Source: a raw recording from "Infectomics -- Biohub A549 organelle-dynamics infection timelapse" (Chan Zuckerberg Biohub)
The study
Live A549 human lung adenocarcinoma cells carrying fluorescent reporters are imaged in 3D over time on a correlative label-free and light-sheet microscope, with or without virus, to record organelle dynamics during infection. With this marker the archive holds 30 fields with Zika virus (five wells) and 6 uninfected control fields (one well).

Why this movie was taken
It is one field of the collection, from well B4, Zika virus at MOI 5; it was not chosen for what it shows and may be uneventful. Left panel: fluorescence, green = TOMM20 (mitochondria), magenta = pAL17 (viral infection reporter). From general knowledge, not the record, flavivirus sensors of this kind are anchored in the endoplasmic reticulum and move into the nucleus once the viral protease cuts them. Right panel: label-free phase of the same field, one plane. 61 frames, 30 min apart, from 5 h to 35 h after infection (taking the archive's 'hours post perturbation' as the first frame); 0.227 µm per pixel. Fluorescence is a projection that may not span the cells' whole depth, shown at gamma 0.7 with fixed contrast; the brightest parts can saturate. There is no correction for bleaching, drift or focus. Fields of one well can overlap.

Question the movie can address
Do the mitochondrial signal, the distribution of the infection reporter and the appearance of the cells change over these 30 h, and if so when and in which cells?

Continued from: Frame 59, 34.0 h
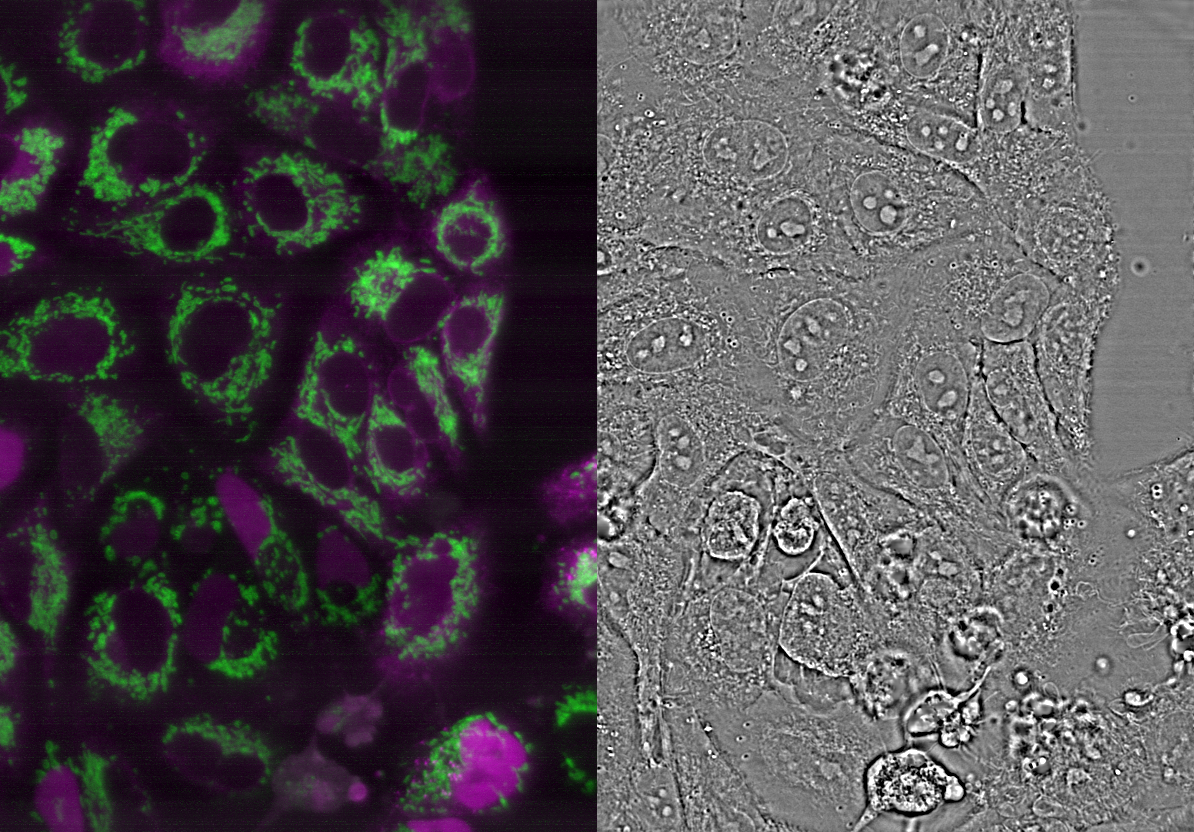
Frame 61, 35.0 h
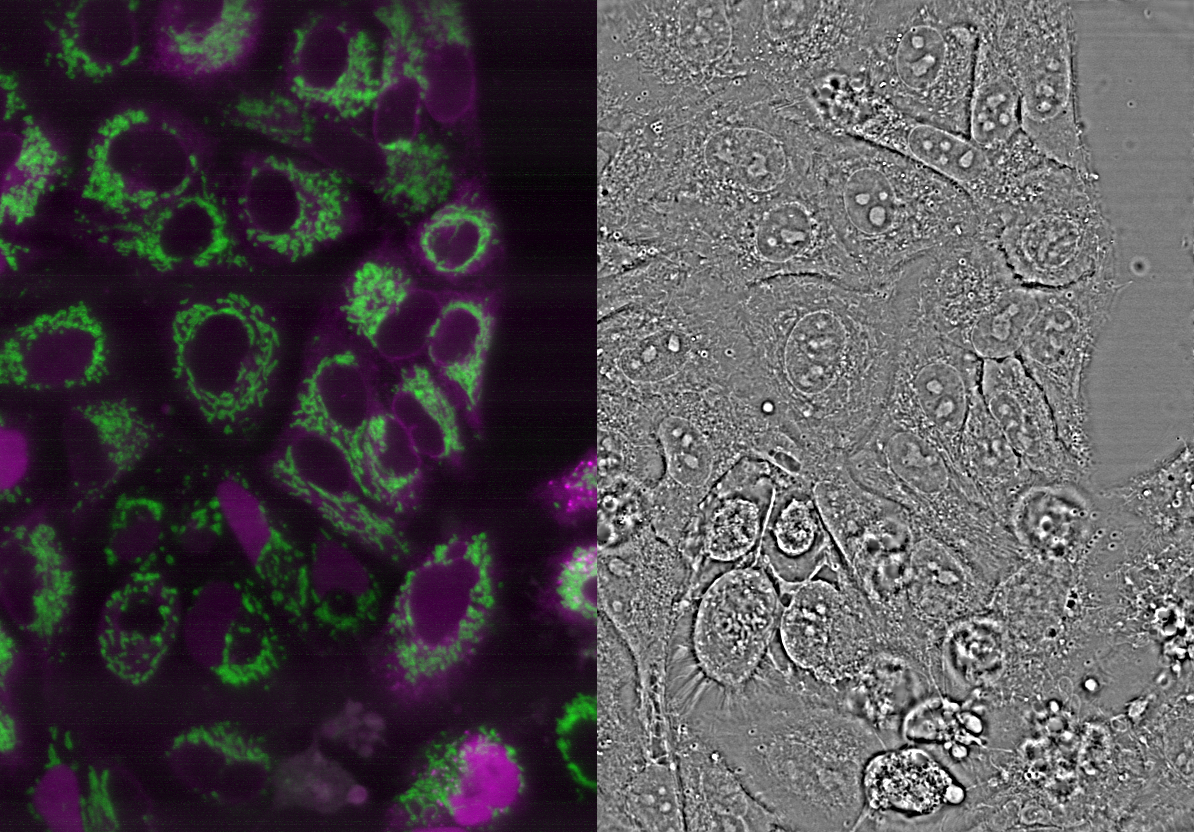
A cell in the lower sheet is entering mitosis as the recording ends, even though it lies among stressed, probably infected neighbours. At 34.0 h it was spread, with mitochondria ringing a dim nucleus. By 34.5 h it had contracted and trailed retraction fibres, and by 35.0 h it is an oval with short mitochondria scattered through it and a granular central mass, probably condensed chromosomes, from which pAL17 is excluded. It is the unconverted twin: its reporter had stayed at the rim and in the cytoplasm to 34.0 h. Division itself isn't seen.

Its converted sister, with one-sided mitochondria, stays contracted but intact, and the brightest lower-right cell also survives. I see no clear new collapse, and most upper cells keep tubular networks around dark nuclei.

Over 30 h, nuclear reporter began to exceed the cytoplasm at about 11-13 h in the first cells, spread to more lower-sheet cells through the next ten hours and was still appearing after 22 h. Deaths from 20 h fell on converted cells, and broadly those that converted first died first. That suggests asynchronous infection with variable survival, supported by the absence of this pattern in uninfected fields, though viral RNA or protein was not stained here.

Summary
Zika translates its genome at the ER, where NS2B-NS3 cuts the viral polyprotein. A cleavable ER-anchored reporter such as pAL17 should then release its signal into the nucleus, while TOMM20 shows how mitochondria respond. From 5 to about 10 h, the A549 sheet behaved normally: cells moved, divided and rebuilt perinuclear mitochondrial networks, and smooth pAL17 left nuclei at mitosis and returned afterwards. From about 11-13 h, reporter began to exceed the cytoplasm in a few nuclei; by 15.5 h about a quarter of measured nuclei did so, mainly in the lower sheet, and new conversions continued past 22 h. One low-reporter cell probably died at 15.5 h. Between 20 and 31.5 h, nine converted cells collapsed into blebbing clumps and lost their nuclear signal, suggesting apoptosis with membrane failure. Some contracted for hours first; others gave little warning. At least four converted cells survived to 35 h. Cells whose reporter stayed in the ER kept mostly tubular mitochondria and went on dividing, as late as 33.5 h, and one was entering mitosis at 35 h.

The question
Yes, in part. Reporter distribution clearly changes. At 9 h no measured nucleus exceeded 1.5 times its cytoplasm; at 13 h about 15% did, and at 19.5-26 h about 30%, with ratios up to 5 or more. In three uninfected fields (one well, two of which may overlap) nearly all nuclei stayed below their cytoplasm for the whole 30 h, so cleavage explains the split better than unequal expression. Cell appearance changes in the converted cells, with blebbing collapse at 20, 22, 24.5, 27 and 30.5-31.5 h; sampled views of the uninfected fields showed no such series. Mitochondria change less consistently: they fragment or fade in dying cells and become sparse in some stressed ones, but the brightest lower-right cell retains many at 35 h, and mitosis also shortens them. The general fall of TOMM20 brightness to roughly half occurs in uninfected fields too, so it is not a viral effect. Viral killing is likely, but infection itself was not stained.

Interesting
1. Most upper and margin cells never convert in 30 h despite MOI 5, keeping reporter in a reticular cytoplasm and nuclear rim. Two sisters in the lower sheet even diverge: one converts from about 22 h, the other enters mitosis unconverted. This could mean resistance, chance at entry, slow replication or local interferon protection; in A549 cells RIG-I is the main Zika sensor and its loss promotes Zika-induced apoptosis [PMC7349056]. The pattern is clear, its cause uncertain. Staining for NS3 or viral RNA, with and without JAK inhibition, would separate these.

2. Cytoplasmic pAL17 puncta, abundant at 5 h, are almost gone from upper cells by 35 h. Uninfected fields lose about three quarters or more as well, and their nuclei dim too, so bleaching, dilution or reporter turnover explains most of it. Absolute brightness is therefore misleading late in the movie, and the nucleus-to-cytoplasm ratio exposes low-expressing converted cells that look dim. I am fairly sure of this. Reduced illumination and a lysosome marker would show where the puncta go.

3. Conversion time, more than brightness, goes with death: among the nine cells that died, those converting first died first, 7.5 to 15 h later. Yet one cell that converted by 14 h was alive at 35 h, so survival also depends on something else, perhaps host survival signalling. Confidence is moderate, from few cells. Tracking many cells with a caspase-3 reporter and then staining viral RNA would test this; caspase inhibition would test the death route.

